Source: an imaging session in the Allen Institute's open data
# Inhibitory cells that thrive on a blank screen, and one picture that lifts them

In the upper layers of this mouse's primary visual cortex, about a third of the inhibitory cells rise strongly whenever the screen stays empty. A stream of flashed photographs holds them down, and when the stream ends they stay high for minutes. One photograph out of eight is an exception. As it repeats, these cells climb for about seven seconds toward their blank-screen level, in a slow swell that could easily be mistaken for a change in arousal.

A second photograph is an exception of another kind. The mouse, which earns water by reporting picture changes, almost never reports its arrival. Yet the inhibitory cells respond to that arrival as strongly as to any in the set.

## The circuit and the experiment

Cortical inhibition comes from several families of cells. Parvalbumin cells inhibit the cell bodies of excitatory neurons, and somatostatin cells inhibit their dendrites. Cells that make vasoactive intestinal peptide (VIP) mainly inhibit somatostatin cells, which inhibit them in return. Layer 1, at the surface, holds further types that act on the tips of dendrites. In this four-month-old female mouse, the calcium indicator jGCaMP8s was targeted to all these families without marking which cell belongs to which. Every family name attached to a result below is therefore an inference.

Eight planes, each 400 µm across and between 42 and 308 µm deep, were imaged about 9.5 times a second. The account rests on 443 cells, leaving out likely duplicates and cells near the borders, some of which drifted out of view. Activity is given as fluorescence in percent above each cell's baseline, and differences as percentage points. Fluorescence in the tissue began to rise within about 50 ms of a picture's onset, so the stimulus and imaging clocks agree.

For an hour, a photograph appeared for a quarter of a second every three quarters of a second, with grey in between. The same picture repeated, typically for nine seconds, until another replaced it. A prompt lick then earned water. On 169 occasions a flash was skipped. Five minutes of grey came before and after the task, and a short repeated film ended the session. At this stage of the protocol the eight pictures are familiar from training. They are named here by their catalogue numbers.

The mouse worked for 28 minutes, reporting 101 of 145 changes with a median delay of 0.46 s. It then quit, and reported only 1 of the remaining 184. It kept running, at an average of 26 cm/s against 41 cm/s before.

## Inhibition near the surface fills the gaps

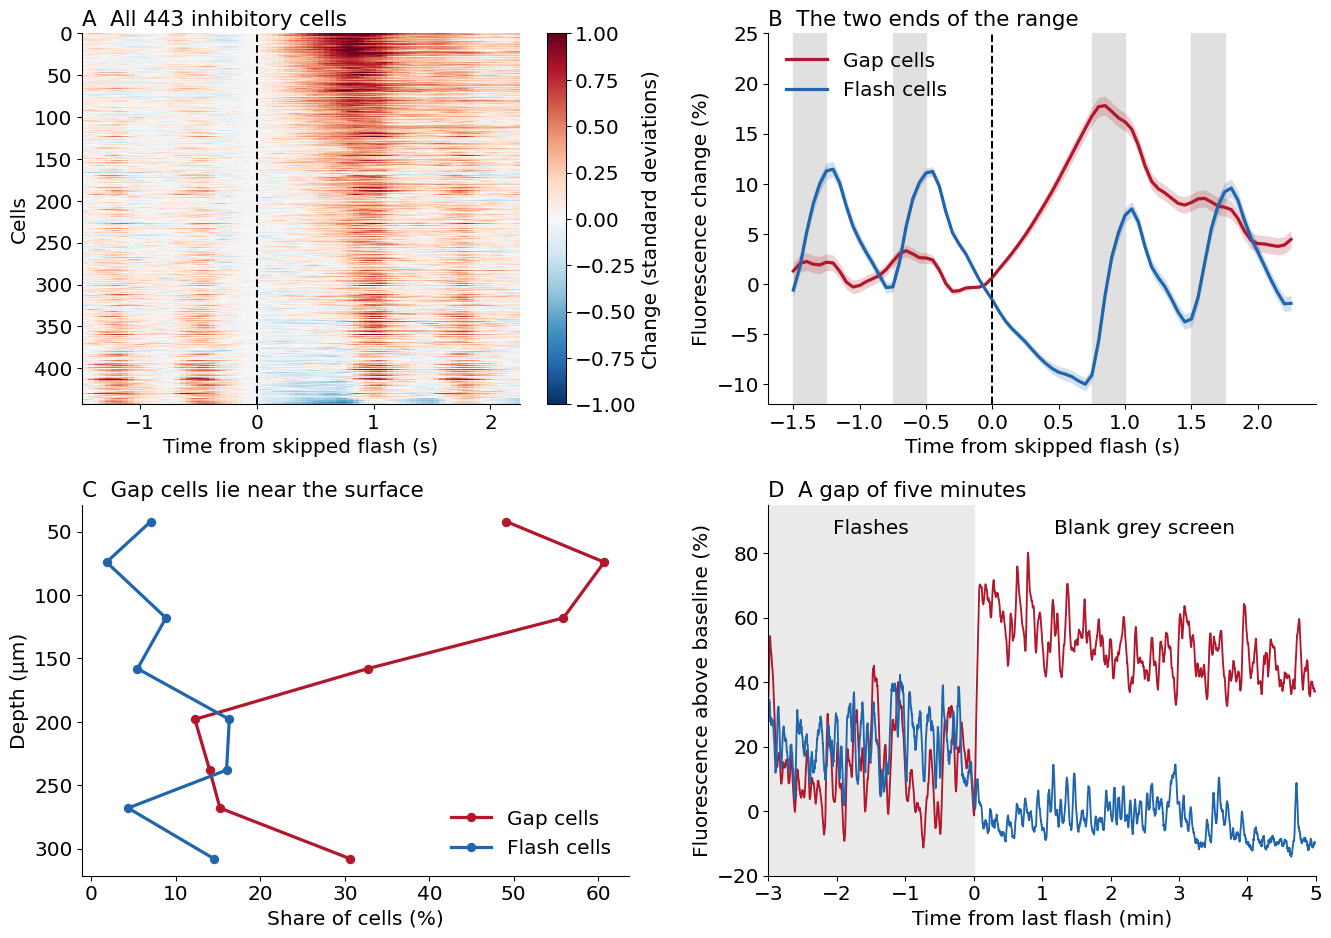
Skipping a flash spreads the inhibitory cells along a range (panels A and B; grey bars mark flashes). At one end, 157 cells (35%) rose by at least 0.3 standard deviations of their own activity, on average by 14 points, before the next picture arrived. I call these gap cells. An ordinary flash lifted them by only 1 to 2 points. At the other end, 41 cells (9%) jumped by 10 points at each flash and sank by 9 points when it failed to come, largely as the signal from the previous flash faded. I call these flash cells. The remaining 245 lay in between, and many combined a small flash response with a small rise in the gap.

The names mark the ends of a continuum, with no sign of separate clusters. A cell's place on it was nonetheless reliable, agreeing between two independent halves of the skipped flashes with a correlation of 0.93. Randomly chosen moments yielded at most one gap cell.

Gap cells made up 55% of the cells at depths of 42 to 118 µm and only 14% at 198 to 268 µm (panel C). Their share recovered to 31% in the deepest plane. Flash cells were about twice as common in the deeper four planes as in the upper four, 13% against 6%.

In this task, identified VIP cells are known to be suppressed by familiar pictures and to ramp up when one is skipped (Garrett et al., 2020, eLife). Many gap cells are probably VIP cells. But gap cells also make up half of the shallowest plane, nominally in layer 1, where other families predominate. The behaviour probably extends beyond VIP cells. One candidate is the Sncg family, which visual stimuli suppress (Bugeon et al., 2022, Nature). Flash cells are plausibly somatostatin or parvalbumin cells driven by their excitatory neighbours.

## Gap cells report an empty screen more than a surprise

A rise after a skipped flash looks like a signal that a prediction has failed. Three observations favour a simpler reading.

First, the rise began about 0.3 s before the missing flash was due, as it did in every ordinary interval. Normally the next picture cut it short. Second, it did not depend on whether the mouse was working. It measured 14 points before the mouse quit and 15 afterwards, and 16 points both during fast running and in the 16 cases when the mouse stood still.

Third, the activity outlasted any plausible surprise (panel D). When the flashes ended, gap cells went from 17% to 61% above baseline in the first minute and were still at 44% in the fifth. Of the 157, 151 were higher on the blank screen, while flash cells dropped from 22% to about baseline. The mouse also ran more at this point, but during fast running alone gap cells still went from 23% to 51%. The reverse happened at the start of the session, when 81% of gap cells fell as the flashes began.

The likely mechanism is steady excitation of gap cells, interrupted by inhibition that each picture recruits. A skipped flash lets them recover for longer. This agrees with spike recordings in the same task, in which visual cortical neurons ramp through the moment of the missing picture without a distinct response (Nitzan and Buzsáki, 2025, Science Advances). A contribution from expectation is not excluded, because the rise did steepen, from 7 points per second just before the flash was due to 25 late in the gap.

Nor is an empty screen their only trigger. The sudden start of the film drove gap cells from 35% to 67%, their highest five seconds of the session, although the mouse slowed down. Over the later repeats they averaged about 25%. The peak was a single event, and may reflect surprise or arousal.

## One picture lifts the gap cells

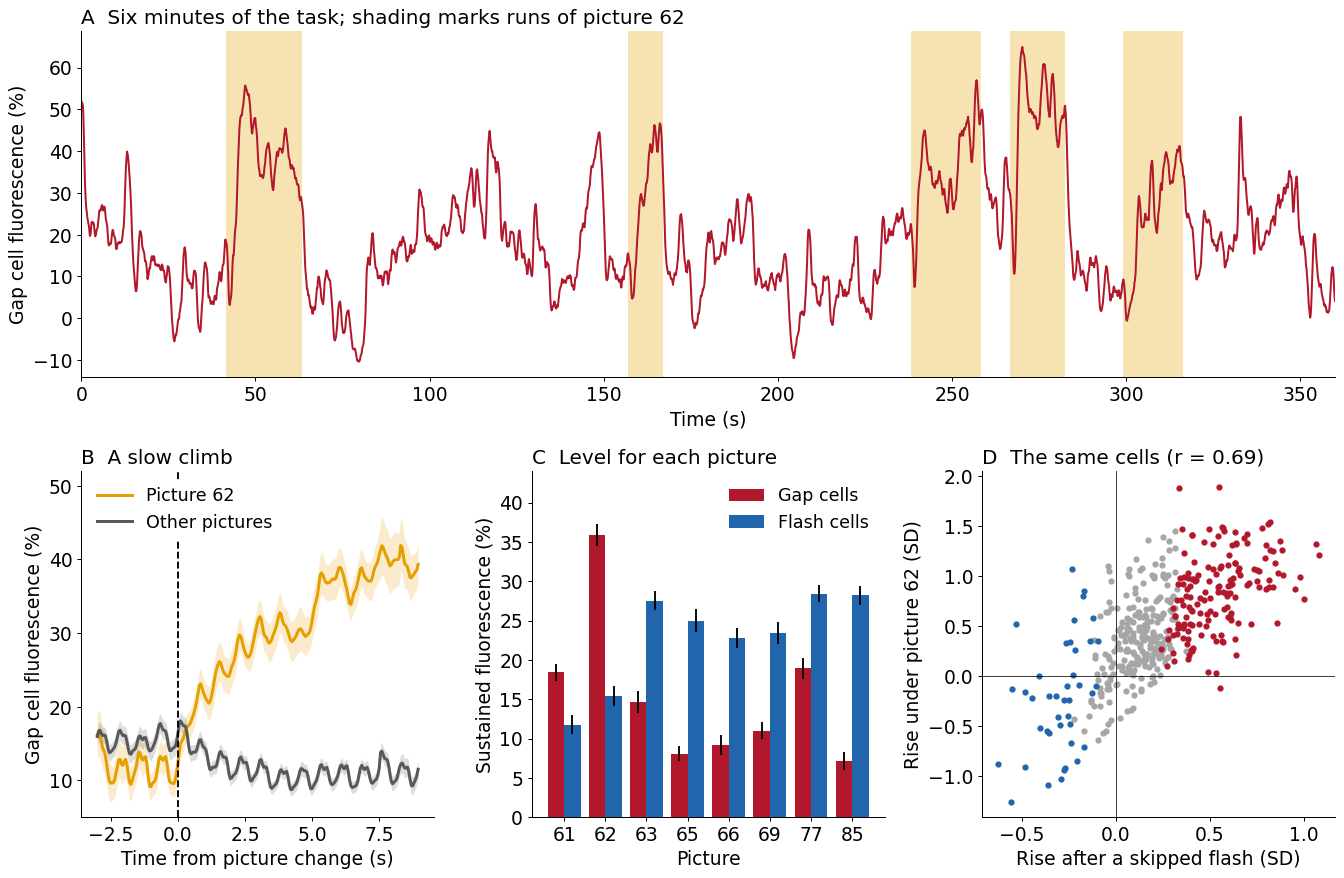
The largest slow waves in gap cells during the task followed picture 62 (panel A). Once it had repeated several times, they stood at 36% above baseline, against 12% for the other seven pictures, which ranged from 7% to 19%. It gave the highest sustained level in 138 of the 157 gap cells, and in 63% of all cells, where an even split would give 12.5%. Yet only 4% of cells made their largest flash-by-flash jump to it. The difference in level was just as large at the end of each grey interval, so light from the picture leaking into the microscope cannot explain it.

The effect built slowly. In the later part of the session, when drinking no longer interrupted it, gap cells got halfway up by the third flash and levelled off around the tenth, some seven seconds in (panel B). When another picture took over, they lost half of the gain by its second flash. The indicator smooths these time courses, but the faster fall suggests that it does not account for the whole climb.

The cells that rose under picture 62 were largely those that rose when a flash of any other picture was skipped (correlation across cells 0.69, panel D). They were also those that rose on the final blank screen (0.59).

Running does not explain the swell. The mouse averaged 37 cm/s under picture 62 and under the others alike. Picture identity predicted 42% of the flash-to-flash variance in average gap cell activity on held-out stretches of repeated flashes, whereas running predicted 7%. The effect survived the mouse's quitting, appeared in planes with and without drift in focus, and remained in 97% of gap cells after the full glow of the surrounding tissue was subtracted. No pupil measurements were available, so a form of arousal tied to this one picture remains possible.

My guess is that picture 62 puts little contrast on the part of the visual field that this patch of cortex serves. VIP cells are known to favour low contrast, while somatostatin cells favour high contrast (Millman et al., 2020, eLife). A weak picture could excite gap cells without recruiting their inhibitors, and mutual inhibition could then widen the imbalance over successive flashes. Flash cells were indeed low under picture 62, at 15% against 24%, though this is clear only once the surrounding glow is discounted.

A simple seesaw is not enough, however (panel C). Picture 61 left flash cells at least as low, at 12%, yet lifted gap cells only to 18%. Nor is picture 62 invisible to the circuit: its first flash raised the whole population by almost 9 points while the mouse was working. The pictures themselves were not available to test the contrast idea.

## The cells register a change that the mouse ignores

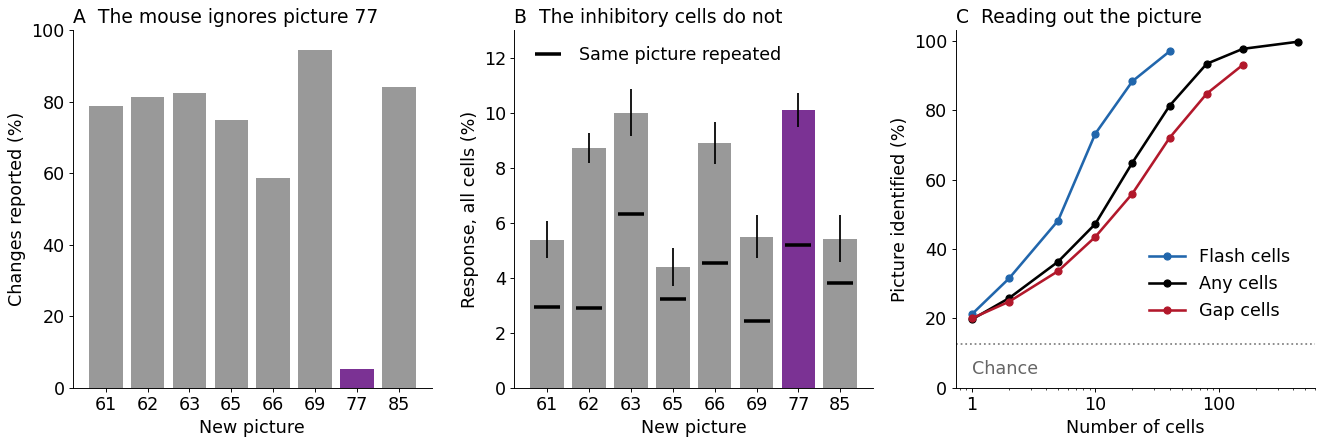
While it was working, the mouse reported only 1 of 19 changes to picture 77, against 100 of 126 changes to the other pictures (panel A). It ran through them at about 42 cm/s. Yet it reported 18 of 19 changes away from picture 77, so it could tell that picture from the rest. A separate habit showed the same exception. The mouse often licked in error when a picture returned after a skipped flash. It did so on 25 of 50 occasions for the other pictures and on none of 9 for picture 77.

The inhibitory cells had no such blind spot. Within 0.3 s, a change to picture 77 raised them by 10.1 points, twice their response to its repeats and well above the 6.8 points for other changes (panel B). Their pattern of activity correctly named the new picture on 16 of the 18 missed occasions, about as often as on reported changes (84 of 101). Among the other pictures, too, the early response was nearly the same whether the mouse licked or not, 6.8 against 6.6 points.

The failure therefore probably lies in how visual activity is turned into a lick. One guess is that the mouse learned to respond to some feature that the other seven pictures share. Another is that strong inhibition suppresses the excitatory output, which was not recorded. Against the second idea, picture 63 drove the inhibitory cells equally hard and was reported on 14 of 17 occasions.

## Picture preferences outlast the will to work

Despite their shared liking for one picture, the cells differed enough to distinguish all eight. On held-out repeated flashes, 10 randomly chosen cells identified the picture 47% of the time, 40 cells 81%, 80 cells 93% and the whole population over 99% (panel C above). Shuffled labels gave 12%. Flash cells were the most informative: 20 of them reached 88%, against 56% for 20 gap cells. Much of this information lay in levels carried over from earlier flashes. The jump at a single repeat gave only about 30% with 40 cells and 65% with all.

Preferences changed little when the mouse quit. A typical cell's profile across the eight pictures correlated at 0.87 between the working and idle periods, compared with 0.94 between interleaved samples and 0.39 between different cells. Without picture 62 it was still 0.80. The single best picture stayed the same in 68% of cells, against 79% for interleaved samples. A readout built on the working period was 97% correct in the idle period.

Response size did change. At matched running speed, the population's response to a picture change fell from 7.3 to 3.8 points, and its response to repeats fell from 3.8 to 2.1. Planes that held their focus declined just as much. The decline was already under way while performance was steady, and there was no clear extra step when the mouse quit. Waning arousal and long-term adaptation are both plausible causes. Stable preferences under a falling gain are what one would expect if fixed connections set each cell's tuning and slower influences scale it.

## Most cells dip at a stop, and flash cells surge at the restart

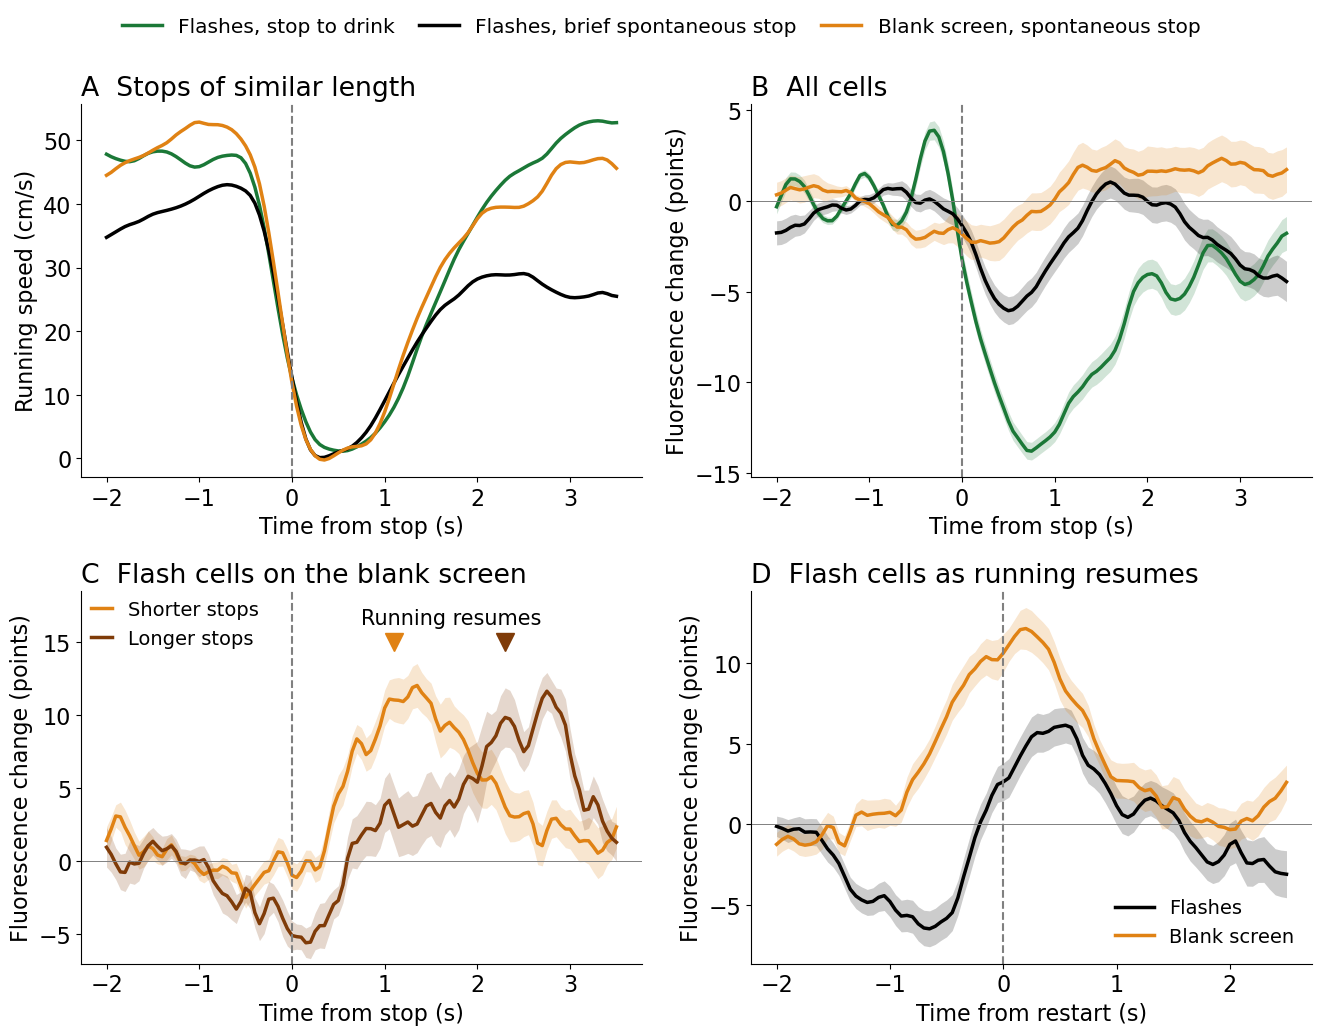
This mouse ran fast and braked hard. During the flashes, 121 spontaneous stops without licking lowered activity by 7 points within a second. The drop was significant in 83% of cells, and only 6 cells rose. It was largest in the two deepest planes. Running was spread widely enough through the population that 40 cells predicted half of the variance in speed on held-out data, and all cells together 81%.

Stops to drink lowered activity by 13 points, against 5 for similarly brief spontaneous stops (panels A and B). Stopping alone thus matches about 40% of what looks like suppression by reward. The remainder could reflect reward, or the greater alertness of the working period, since nearly all spontaneous stops came after the mouse quit.

On the blank screen, 30 stops, mostly brief, changed the population average by less than 1 point, although gap cells still dipped by 4. Stops in the last twelve minutes of the task had their full effect, so time in the session does not explain the difference. Nor, probably, does movement of the brain, which should not depend on what the screen shows.

Flash cells, which fell by 7 points at stops during the flashes, rose by 5 on the blank screen. But this rise followed the restart more closely than the stop. It began while the mouse stood and peaked about 0.2 s after it set off again, later after longer stops (correlation 0.70, panel C). Flash cells climbed by about 10 points around the restart on either screen (panel D). What the blank screen largely removed was the dip beforehand.

Running is known to raise activity in all three major inhibitory families during visual stimulation, whereas somatostatin cells largely lose this response in darkness (Pakan et al., 2016, eLife). With pictures present, running probably amplifies visual excitation, so most cells lose drive at a stop. On a blank screen flash cells have little drive to lose. Their surge may come from a separate input tied to starting to move. One result fits poorly: 17 stops during the film produced only an uncertain 2-point drop, although visual drive was strong.

## Gap cells act together, largely apart from flash cells

Beyond what picture, running and slow drift explain, the cells still fluctuated together. Pairs in different planes correlated at 0.13 on average, against zero when shifted in time. One common fluctuation carried 18% of the remaining variance and moved 94% of the cells in the same direction.

The sharing was uneven. Pairs of gap cells correlated at 0.23, pairs of flash cells at 0.10 and mixed pairs at 0.03. Subtracting all surrounding glow lowered these values to 0.18, 0.08 and about zero, leaving their order intact. Gap cells formed no obvious patch across the cortical surface, and their coupling declined only from 0.28 between near neighbours to 0.20 beyond 300 µm. The pattern of which pairs fluctuated together held between the working and idle periods (correlation 0.83) and partly on the blank screen (0.54).

Gap cells and flash cells thus oppose each other mainly when the stimulus changes. They did so again during the film, where their average time courses correlated at −0.64. Their unexplained fluctuations were nearly uncorrelated, which could mean weak coupling, or mutual inhibition masked by a shared input. A widespread input to gap cells, perhaps cholinergic or from higher cortical areas, would explain their coupling across the field, but that is a guess.

All of this comes from one patch of cortex in one mouse, and the special status of pictures 62 and 77 may belong to this patch and this animal. The broader suggestion is that many superficial inhibitory cells build up over seconds when strong visual input is lacking, although an abrupt new stimulus can also drive them. If they inhibit other inhibitory cells, they would raise the sensitivity of the cortex when there is least to see.

